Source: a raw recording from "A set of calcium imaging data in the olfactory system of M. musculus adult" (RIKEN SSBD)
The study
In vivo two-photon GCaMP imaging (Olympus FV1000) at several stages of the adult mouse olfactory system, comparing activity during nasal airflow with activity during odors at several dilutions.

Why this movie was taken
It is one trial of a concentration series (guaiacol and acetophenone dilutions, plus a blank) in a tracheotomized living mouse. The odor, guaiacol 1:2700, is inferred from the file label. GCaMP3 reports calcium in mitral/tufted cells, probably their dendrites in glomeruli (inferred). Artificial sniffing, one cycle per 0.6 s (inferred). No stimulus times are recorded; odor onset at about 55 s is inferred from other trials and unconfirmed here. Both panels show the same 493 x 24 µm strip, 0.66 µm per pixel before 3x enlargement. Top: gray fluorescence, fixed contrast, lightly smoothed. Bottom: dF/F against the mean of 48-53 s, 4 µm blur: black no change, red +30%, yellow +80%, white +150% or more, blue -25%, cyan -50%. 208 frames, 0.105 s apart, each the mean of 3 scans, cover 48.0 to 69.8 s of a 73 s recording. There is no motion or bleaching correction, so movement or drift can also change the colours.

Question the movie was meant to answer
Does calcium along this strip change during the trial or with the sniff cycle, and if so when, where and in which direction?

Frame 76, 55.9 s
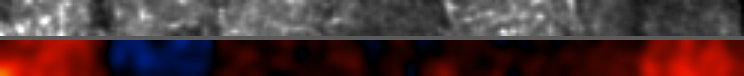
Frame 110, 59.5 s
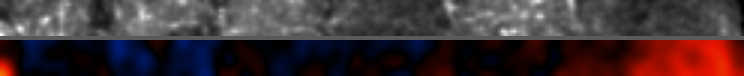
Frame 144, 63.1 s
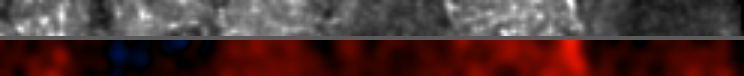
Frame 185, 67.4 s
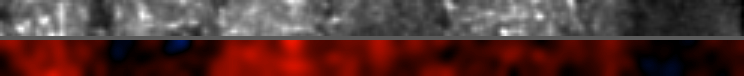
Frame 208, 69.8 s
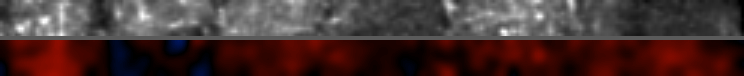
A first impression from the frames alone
One extra-large shared pulse just before the odor response collapses. Seen: after sagging from its first peaks near 57 s, the dim neuropil reaches its highest level, about 67%, at 61.4 s, as a sharp bright band in the kymograph. In the same sniff the end patch jumps from about -16% to +26% and the 90 µm patch rises. The end patch is low again by 62.3 s and the dim neuropil has fallen sharply. Notes record a similar late pulse in two stronger guaiacol trials. Inference: a shared surge at a reproducible time points to delivery, such as a pressure or odor transient when the valve closes, although a circuit event such as brief release from inhibition is possible. If it comes from delivery it gives an internal estimate of odor offset. If not, it is a network-wide burst that breaks through ongoing suppression.

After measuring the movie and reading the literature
One spot surges as the smell stimulus ends
In four of five trials from one mouse, including the one labelled no-odor, one spot in the brain's smell centre gave an extra-large response to a single sniff just as stimulus-driven activity was ending; the trial with a strong different odor did not show it, and what causes it is untested.

First, what is missing. There is no valve, flow or odor trace, duration was not varied, and each condition is one trial in one mouse. The cause is therefore untested. One of five trials, acetophenone 1:100, shows no surge.

Glomerular patches in this strip follow each artificial sniff. The oversized pulse at 61.4 s is real in the dim patch (425-480 µm): 0.68 dF/F after four sniffs at 0.31-0.43. A cycle mean, which does not depend on where frames fall in the sniff, gives +0.250 above the previous three sniffs, with a baseline maximum of 0.044. The end patch jumps in the same sniff (+0.193). The patch at 90 µm does not; the 90 µm-wide patch at 295-385 µm only starts a slower rise.

The dim-patch surge occurs in 4 of 5 trials: guaiacol 1:2700, 1:900, 1:300 and the blank (+0.128, baseline maximum 0.051, largest of 32 sniffs). In acetophenone that patch falls (-0.194). The end-patch surge holds in 2 of 5; in 1:300 it fails the robust test. In 1:900 the trough-to-peak swing is no larger than on the preceding sniff, so there the claim rests on peak and cycle mean.

Surge peaks, 61.37-61.80 s, follow each trial's sniff phase. On the next sniff, stimulus drive in other patches is gone in 4 of 5 trials; in 1:2700 this is less clear. I infer one event near 61.1-61.3 s, at stimulus switch-off. That makes it a useful offset mark.

The mechanism is open. The blank shows guaiacol is not required, but it is no null stimulus, because its end patch responds for six seconds. A concentration overshoot is less likely: a guaiacol-driven patch falls on that sniff in 1:300, and the surge does not grow with guaiacol concentration. A flow or pressure change at valve switching is my first choice, near 50%; airflow is known to engage the bulb. Circuit offset activity is the main rival, near 30%.

Averaging, blur or the baseline choice could change its size but not single out one sniff; shifts and sharpness argue against motion, although small axial movement remains possible.

The nearest paper opened, PMC3578271, shows OFF cells near glomeruli that track stimulus duration. What remains new is small: a one-sniff enlargement in an already excited mitral/tufted patch, also in a nominal blank. The likely source paper could not be read. The test needed is varied duration with flow and odor recorded, balanced valves and an empty line.

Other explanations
1) Circuit offset response or release from inhibition (about 30%). For: the suppressed end patch jumps for one sniff in 1:2700 and 1:900; OFF responses are published. Against: the end-patch jump is not robust in 1:300 and absent in blank and acetophenone; the dim patch was excited, or in the blank near baseline, not suppressed; the surge falls on the last driven sniff, not after it. Inhibition was not measured.
2) Odor-concentration overshoot at valve closing, or trace odor (about 12%). For: surge is larger with guaiacol than in the blank. Against: in 1:300 the guaiacol-driven 220-290 µm patch falls in that sniff (-0.094, baseline maximum 0.070); acetophenone patches fall or stay flat; surge size does not grow with concentration (+0.250, +0.215, +0.176 from weakest to strongest guaiacol), though the stronger responses start higher and may be nearer saturation.
3) Spontaneous network burst (about 5%). Against: 4 of 5 trials within one sniff of each other.
4) Motion, focus, display, averaging or laser artefact (about 3%). Against: shifts, sharpness, patch-specific map, gray panel. Small axial motion is not fully excluded.

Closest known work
Nearest opened: PMC3578271 (passages), juxtaglomerular neurons with transient calcium rises at odor offset that move with stimulus duration. Same: transient at stimulus end in mouse bulb. Differs: single cells with no odor-on response shown, not a mitral/tufted patch; single-sniff gating and a blank response do not appear in the passages read. Left as new, at most: a one-sniff enlargement in a patch already excited, seen also in a nominal blank; duration tracking is not shown here.
PMC13066794 (opened, passages): OFF responses in mouse bulb and locust, anticorrelated with ON, lasting long after odor. Same: offset-linked. Differs: persistent, not one sniff.
PMC12506969 (opened, passages): airflow without odor engages bulb inhibitory circuits. Same: airflow sensitivity. Differs: no valve-off surge in the passages read.
PMC8059884 (opened, passages): diverse glutamate time courses, some decaying slowly after odor offset. No one-sniff surge in the passages read.
PMC11908152 (opened, one passage on delivery): mitral/tufted glomerular concentration responses; no test of this point.
PMC6596515 (airflow patterns in the bulb, cited): not openable.

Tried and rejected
End-patch surge as a general guaiacol effect: narrowed from 3 of 3 to 2 of 3 after the cycle-mean test. Lateral motion, duplicates, saturation, loss of sharpness: not supported in the four surge trials; acetophenone sharpness does change (0.189 against 0.157±0.009), probably with its large responses. Global brightness: rejected by the patch map. Extra or mistimed sniff: rejected, phase is stable through 61.2-62.4 s in the 90 and 180 µm patches of 1:2700, 1:900, 1:300 and blank; not usable in acetophenone, where the response reshapes the cycle. Fixed clock-time flash: the rise follows sniff phase. Guaiacol-specific event: rejected for the dim patch by the blank. Positive control: the same cycle-mean measure ranks a few other sniffs above the pulse in 1:900 and 1:300 (rank 3), where large onset responses are visible.
Raw-data processing: each frame averages 3 scans and a sniff spans about 5.7 frames, so peak heights jitter; the cycle mean, which is insensitive to this, keeps the dim-patch result. Baseline 48-53 s, blur and unsubtracted offset change the size of dF/F, especially in a dim patch, but cannot make one sniff stand out. Drift cannot make a one-sniff event. The excerpt ends at 69.8 s and shows only a 24 µm-wide strip, so patches outside are unknown. First shift script failed.

